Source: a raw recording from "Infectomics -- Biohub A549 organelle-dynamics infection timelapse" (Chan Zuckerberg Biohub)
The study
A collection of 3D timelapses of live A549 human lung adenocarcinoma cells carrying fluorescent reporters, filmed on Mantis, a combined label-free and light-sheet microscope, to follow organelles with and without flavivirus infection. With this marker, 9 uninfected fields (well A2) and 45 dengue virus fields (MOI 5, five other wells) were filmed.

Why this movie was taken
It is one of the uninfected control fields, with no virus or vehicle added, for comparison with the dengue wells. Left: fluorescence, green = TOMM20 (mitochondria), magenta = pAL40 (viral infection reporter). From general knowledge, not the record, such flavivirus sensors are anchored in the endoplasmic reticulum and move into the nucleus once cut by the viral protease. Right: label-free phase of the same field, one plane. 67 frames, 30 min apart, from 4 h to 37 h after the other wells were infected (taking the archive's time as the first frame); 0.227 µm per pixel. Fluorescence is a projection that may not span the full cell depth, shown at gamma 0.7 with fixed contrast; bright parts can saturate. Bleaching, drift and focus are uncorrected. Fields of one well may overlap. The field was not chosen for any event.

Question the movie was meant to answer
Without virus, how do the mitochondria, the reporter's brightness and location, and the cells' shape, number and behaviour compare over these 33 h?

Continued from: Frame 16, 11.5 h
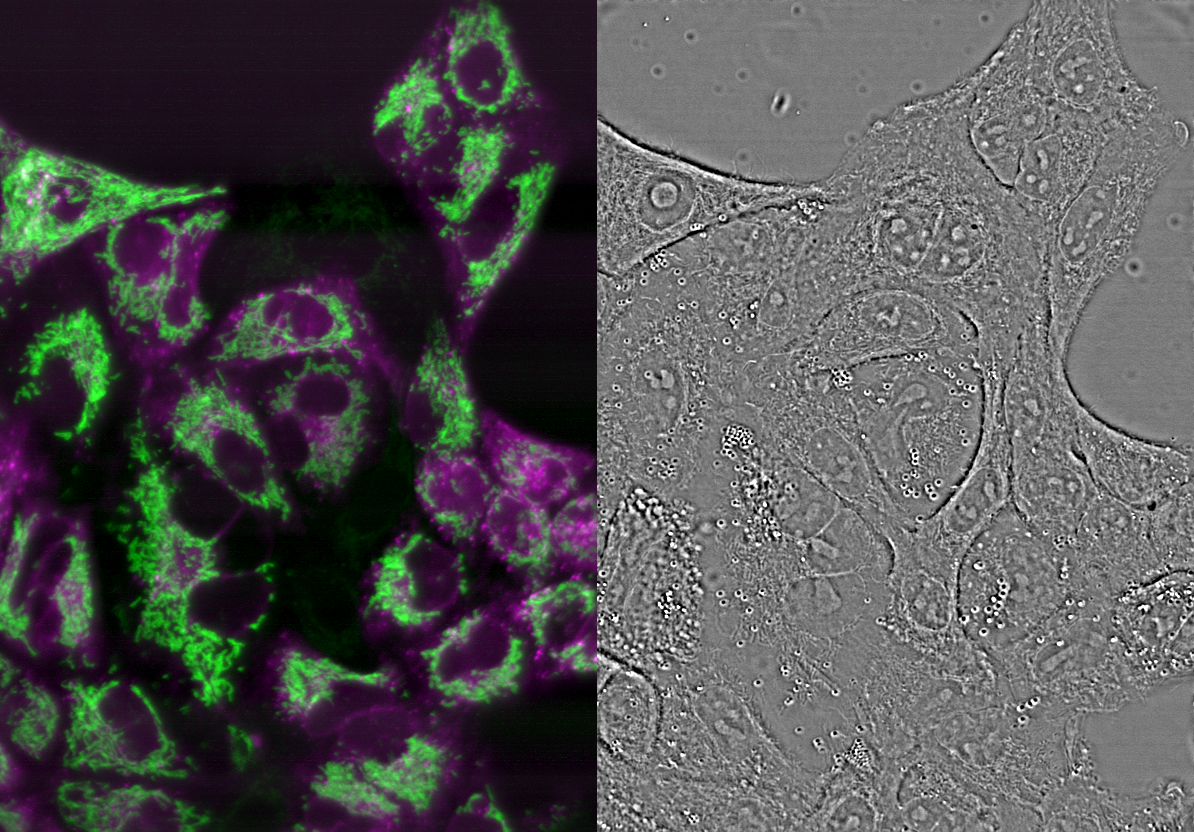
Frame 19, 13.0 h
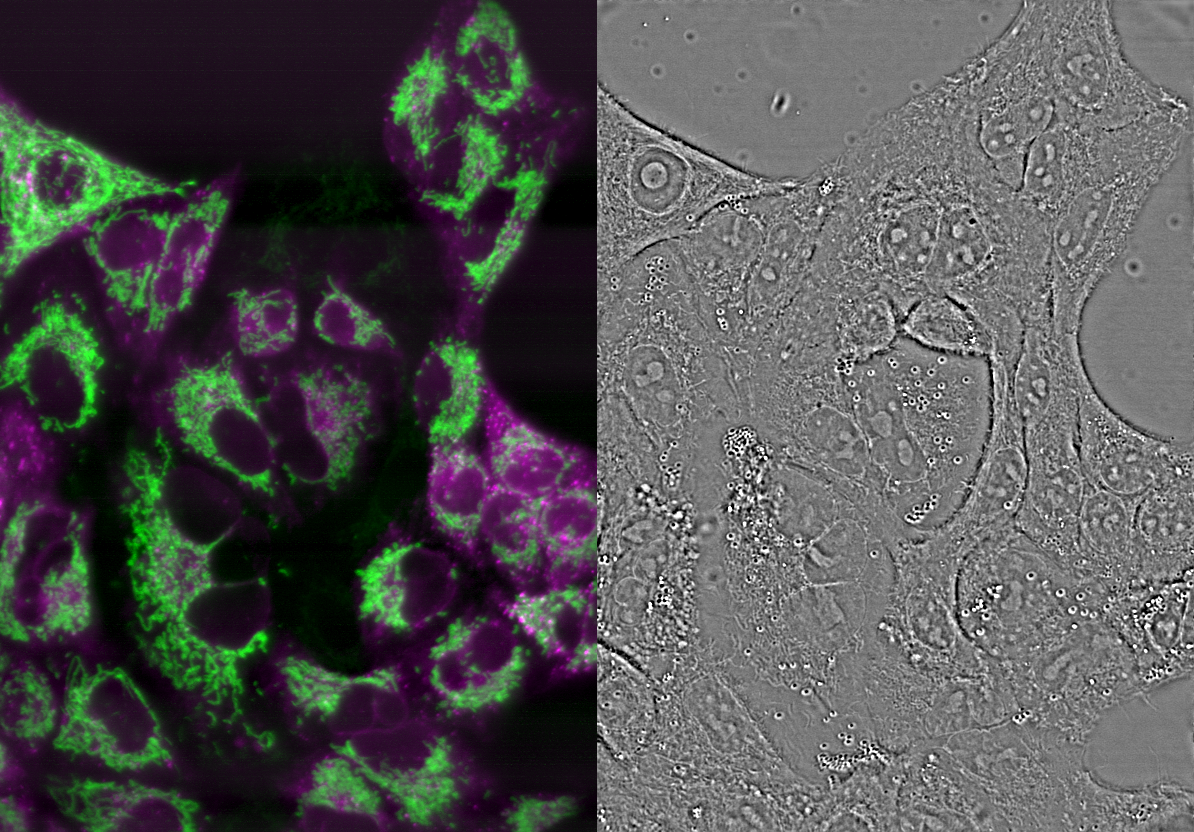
A sixth cell, directly above the central granule-rich cell, divides. At 12 h its mitochondria still ring a large nucleus; by 12.5 h it has rounded, with a bright phase edge and short mitochondrial filaments around an irregular dark centre, where condensed chromosomes probably exclude them. By 13 h two small daughters, each with mitochondria around a newly resolved nucleus, meet only at a bright point in phase, probably the cytokinetic bridge. Reporter over their nuclei is about 0.6 of that in the surrounding cytoplasm, so division again does not mimic cleavage.

The fifth division is now firmer: the strongly reporter-labelled group contains four cells with separate, mitochondria-ringed nuclei.

The fused, intensely TOMM20-labelled cell has evened out its label. The brighter end of its mitochondrial column exceeded the other about 1.8-fold at 9.5 h and 1.3-fold at 11 h; by 12.5 h they match. Mitochondrial fusion, division and transport have probably mixed the two parents' mitochondria within about 7 h, near the fast end of the 7-24 h reported after induced cell fusion (PMC2912852).

In the granule-rich cell, the mitochondria leave the space they had encircled and gather on one side. The two spaces merge into one indented outline, favouring a single lobed, turning nucleus. Below the spindle-shaped cell, the right-hand neighbour pushes out a pointed, reporter-labelled tip, probably through actin-driven protrusion.

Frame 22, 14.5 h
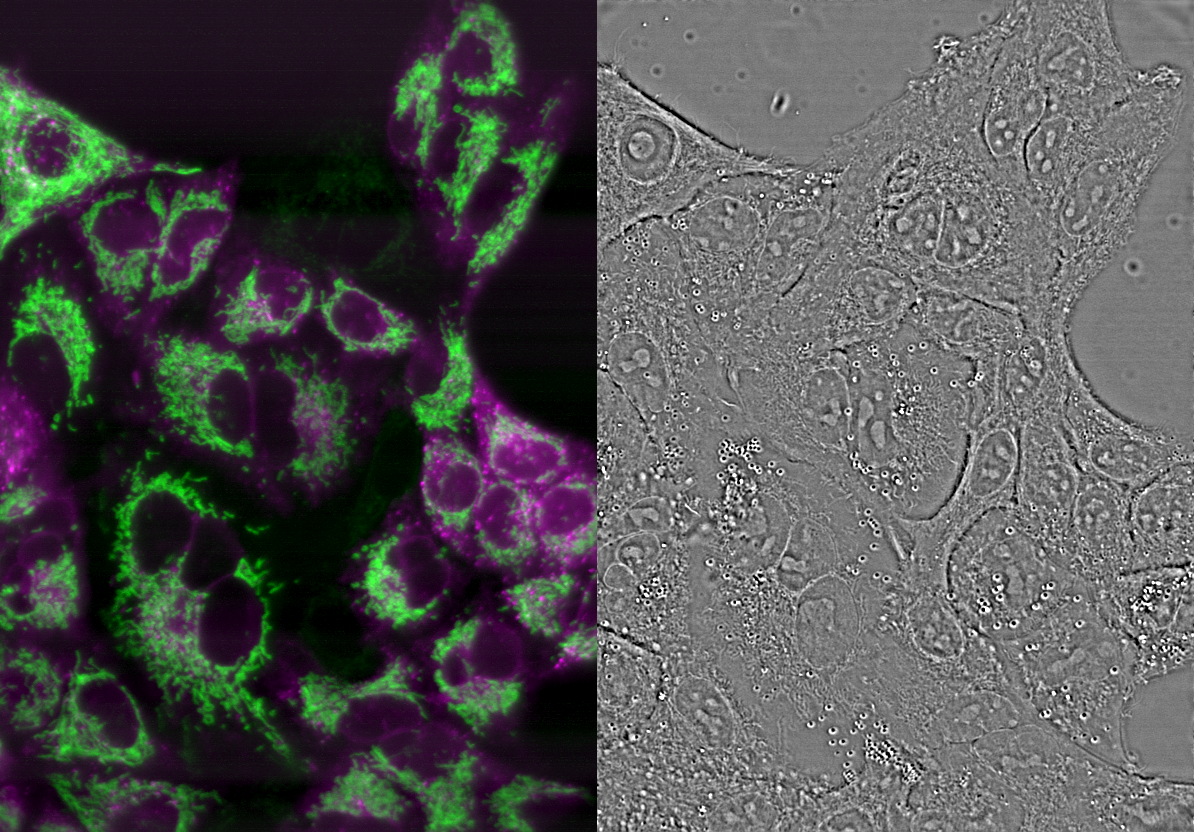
The sixth division ends in recovery: both daughters flatten by 13.5 h, and by 14.5 h their nuclei have enlarged. In the left daughter, mitochondria and reporter gather beside the nucleus, probably around the microtubule-organising centre. Its slight nuclear haze stays weaker than this cytoplasmic signal, so it is not convincing evidence of cleavage. No new division appears.

The fused, intensely TOMM20-labelled cell redistributes its mitochondria fastest between 13.5 and 14 h, when they arch over the upper nucleus. By 14.5 h they wrap much of the cluster of three nuclei, with equal brightness from end to end. A single evenly labelled network around all three is what one trinucleate cell should show; the thin reporter-labelled seams are probably ER squeezed between nuclei.

The granule-rich cell's nucleus now lies flat against its left neighbour's along another reporter seam. Mirror-image mitochondrial masses suit either two abutting cells or a binucleate one. At the upper free margin, small phase-rough protrusions appear, probably actin-driven ruffles.

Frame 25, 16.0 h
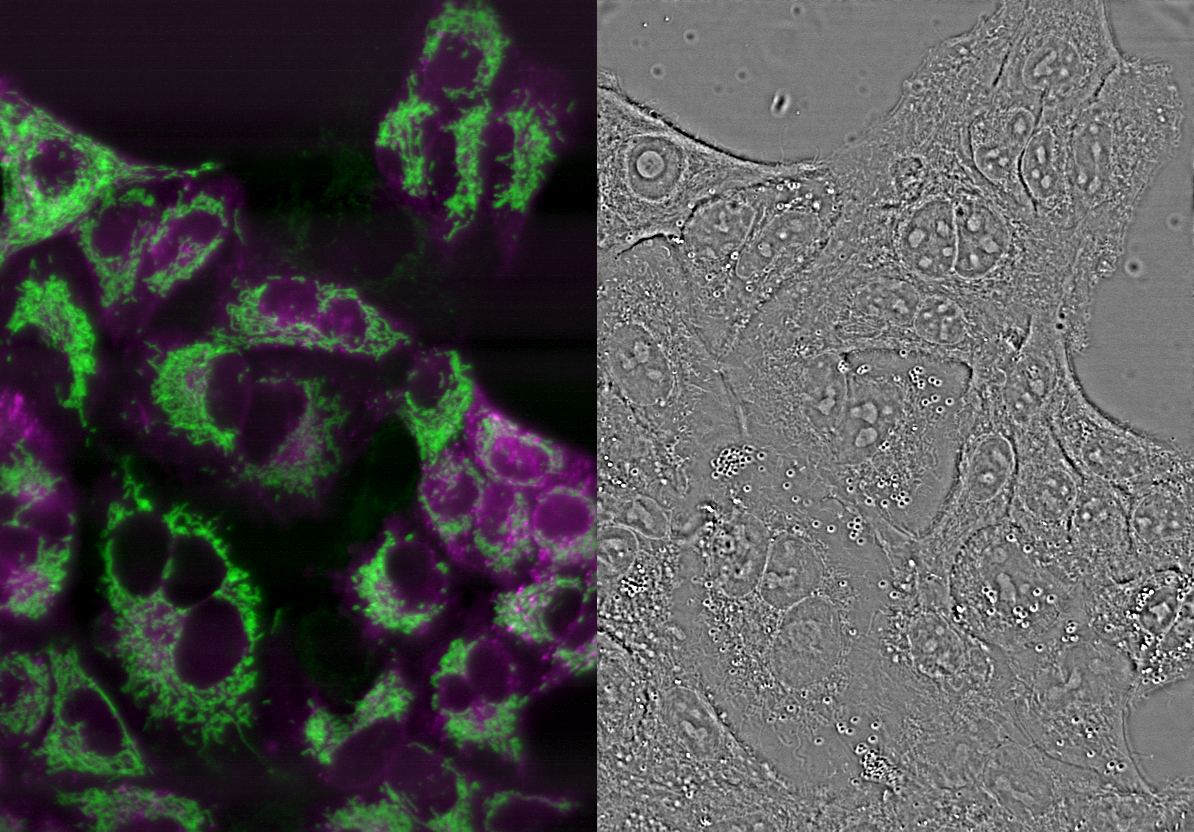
The two daughters of the sixth division draw back together. Their cell bodies, separated by a gap at 14.5 h, meet by 15 h, and by 16 h one continuous band of mitochondria surrounds two adjoining nuclei. They may be re-adhering sisters or a binucleate cell formed when a persistent cytokinetic bridge regressed. Their nuclei carry more reporter haze than most neighbours, but the crowded cytoplasm could add overlap, so this is a background level to watch rather than evidence of cleavage. No new division appears.

The fused, intensely TOMM20-labelled cell withdraws its trailing mitochondria by 15.5 h into a compact collar around its three nuclei. By 16 h mitochondria enter the seam between the upper two, so the cytoplasm there is wide enough to carry them.

At the right of the upper group, the edge cell ruffles at 15 h, then spreads a broad sheet into free space. Its elongated mitochondrial mass shortens as the lower end withdraws, fitting actin-driven protrusion with rear retraction.

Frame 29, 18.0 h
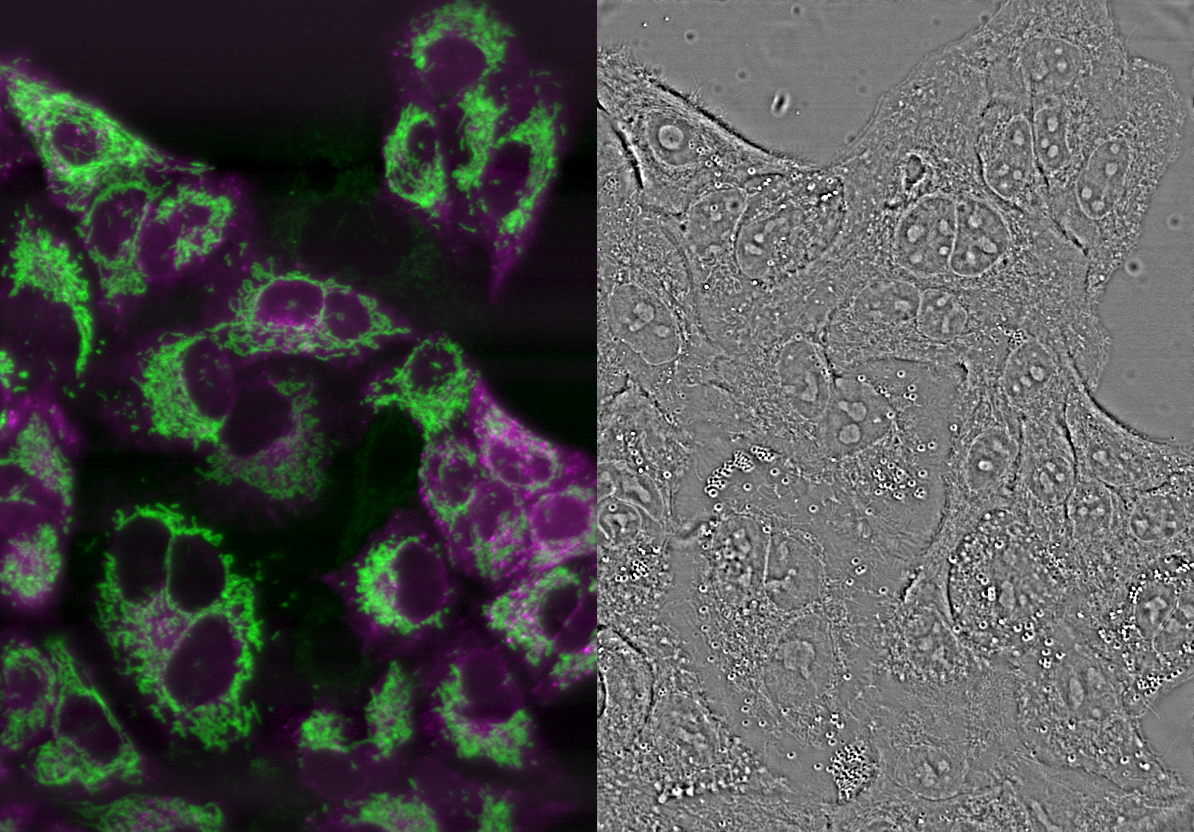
The cells keep moving and rearranging, with no clear new division. In the sixth-division pair, mitochondria extend along the seam between the two nuclei from 16.5 h and form a nearly continuous line there by 18 h, inside one shared outer band. This fits either a binucleate cell or two sisters with mitochondria lined up along their border. Their nuclear reporter haze rises and falls instead of building up, so it still does not indicate cleavage.

The granule-rich cell swings its mitochondria beneath its nucleus, losing the mirror symmetry with its left neighbour as their nuclei offset. Its consistently weaker TOMM20 also favours two abutting cells, since shared cytoplasm should even out the label, as it did in the fused cell.

In the fused, intensely TOMM20-labelled cell, mitochondria now run the length of the upper seam. The triangular edge cell narrows quickly between 17.5 and 18 h as its nucleus shifts, probably through actomyosin-driven retraction. Meanwhile the right-hand upper cell's mitochondria spread from one side to flank its nucleus.

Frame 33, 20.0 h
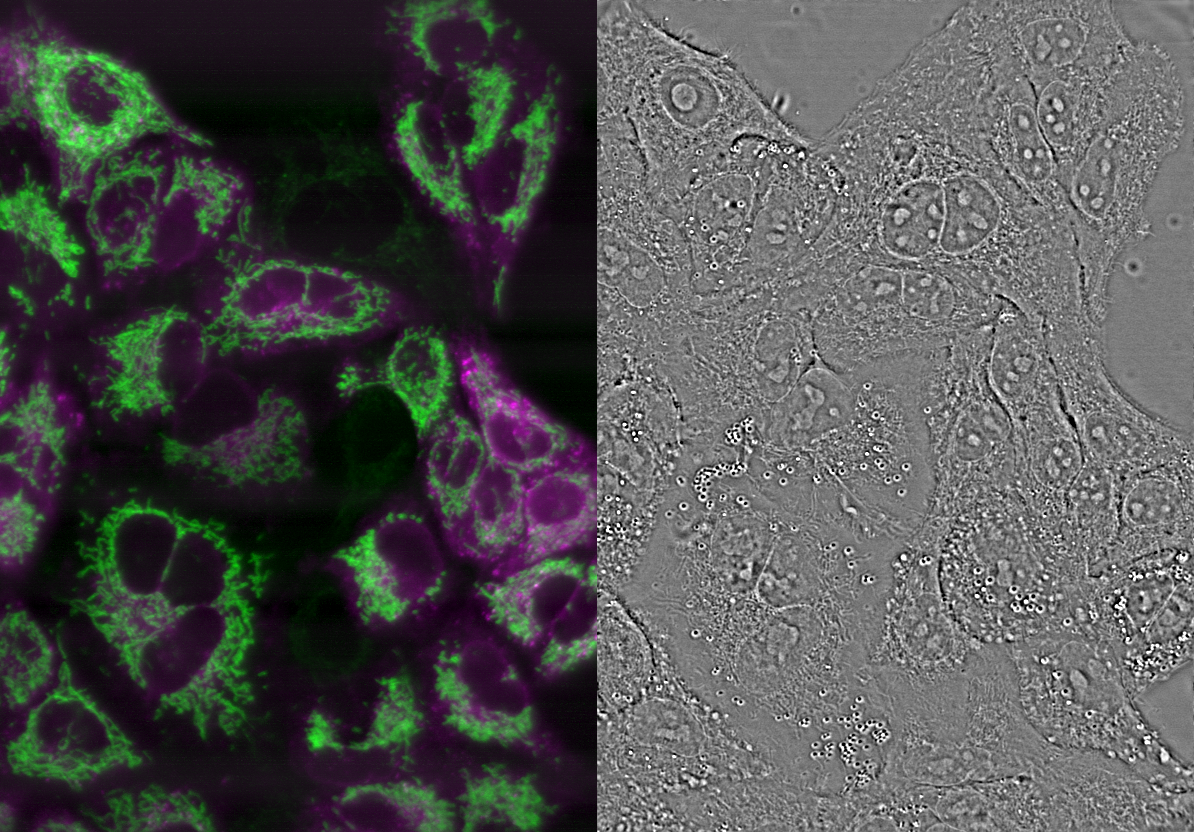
The cells keep migrating and redistributing organelles, with no clear division. A sharp, branching phase boundary forms between the nuclei of the granule-rich cell and its left neighbour from about 19 h and remains at 20 h. It probably marks two adhering cells pulling at their shared border, which strengthens the case against a binucleate cell. Their mitochondria withdraw to opposite outer sides, the granule-rich cell's forming a wedge beyond its nucleus.

In the intensely TOMM20-labelled cell, mitochondria largely leave the outer left side of the lowest nuclear space yet still line the upper seam. Beyond its mitochondria, a tight granule cluster loosens after 18.5 h, perhaps by motor transport or cytoplasmic flow; this cell's edge is too unclear to assign ownership.

The triangular edge cell sends out a brief protrusion at 18.5 h, then broadens as its nucleus advances. In the sixth-division pair, the mitochondrial seam persists and nuclear reporter haze does not build up, still arguing against cleavage.

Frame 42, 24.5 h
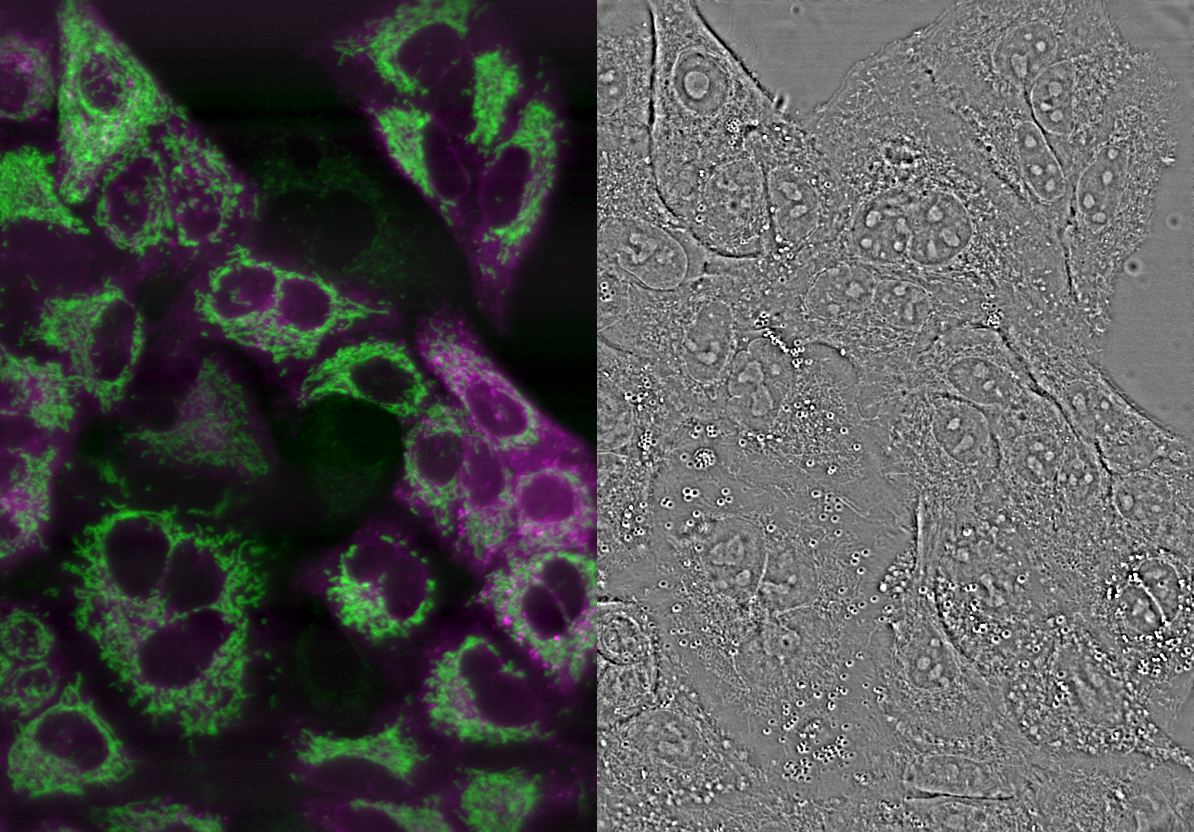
A seventh cell, at the left-hand margin beside the lower patch, divides. At 20 h its mitochondria surround a broad nuclear region. It has rounded, with a bright phase edge, by 22.5 h, is a compact ball at 23 h and is two daughters by 23.5 h; at 24.5 h each has mitochondria around a small dark centre. Neither shows clear nuclear reporter gain.

The triangular edge cell withdraws its right-hand tip and narrows, mostly between 24 and 24.5 h. Its mitochondria taper toward the opposite lower corner, fitting actomyosin-driven retraction and a change of direction. Beneath it, the right-hand neighbour's mitochondria spread from a one-sided cap to surround its nucleus.

The granule-rich cell's clustered granules disperse, while its mitochondrial wedge remains filamentous. In the sixth-division pair, the mitochondrial seam persists without sustained nuclear reporter gain, still leaving its binucleate status open. The intensely TOMM20-labelled cell again wraps mitochondria around the outer left of its lowest nucleus, so their earlier withdrawal was reversible.

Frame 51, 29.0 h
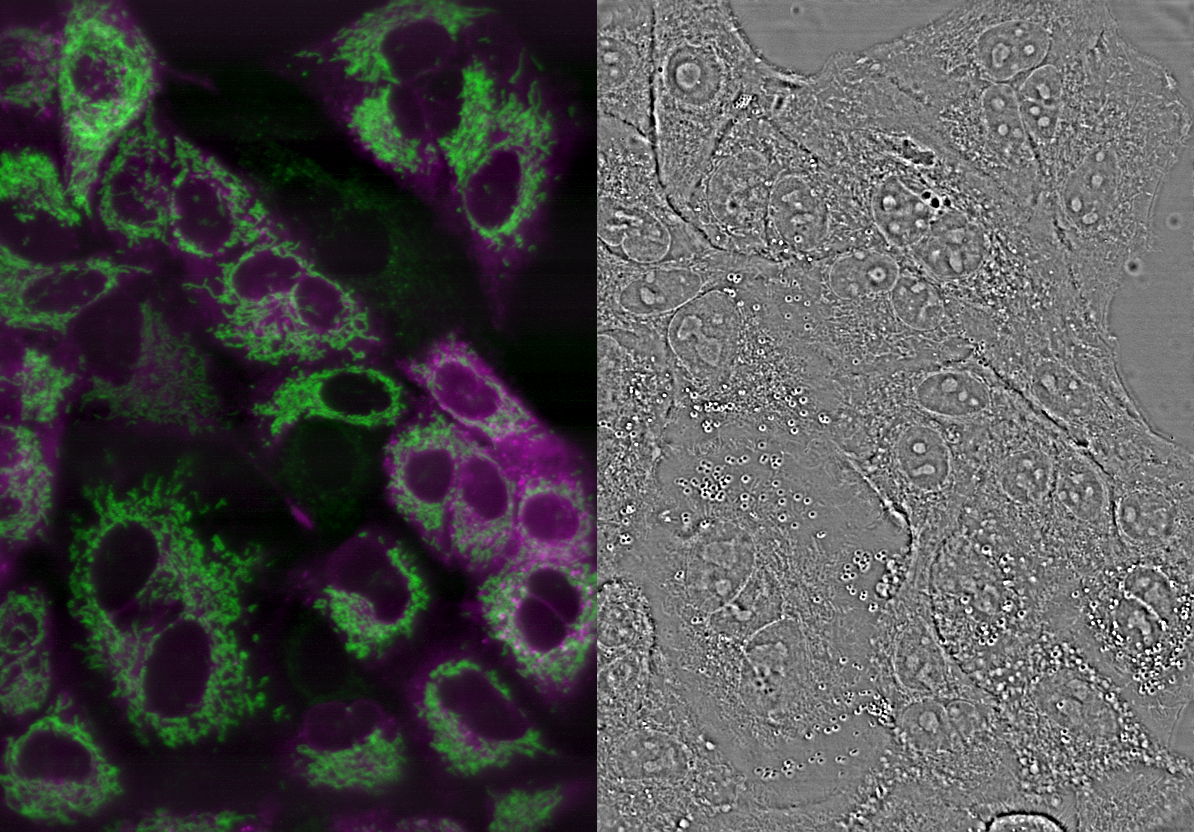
The central granule-rich cell and its left neighbour are separating, which makes a binucleate cell very unlikely. By 26 to 27 h the neighbour's nucleus turns from upright to lying along the patch, with its mitochondria streaming out behind it. The granule-rich cell's nucleus, meanwhile, moves to the opposite side of its weakly labelled mitochondrial wedge. Each cell probably repositions its nucleus with its own cytoskeleton.

In the intensely TOMM20-labelled cell, the lowest nuclear space shifts beneath the upper ones by 27 h. At 29 h only two spaces are clear: mitochondria probably overlie the third, as a nucleus is unlikely to have been lost. In the sixth-division pair, mitochondria gather in one mass below both nuclei, slightly favouring shared cytoplasm.

The seventh division's daughters flatten at the left-hand margin. A bright-edged cell appears at the lower margin at 29 h, possibly entering mitosis, but the field cuts it off. Reporter haze in the strongly labelled nuclei stays below the surrounding cytoplasmic signal, with no convincing sign of cleavage.

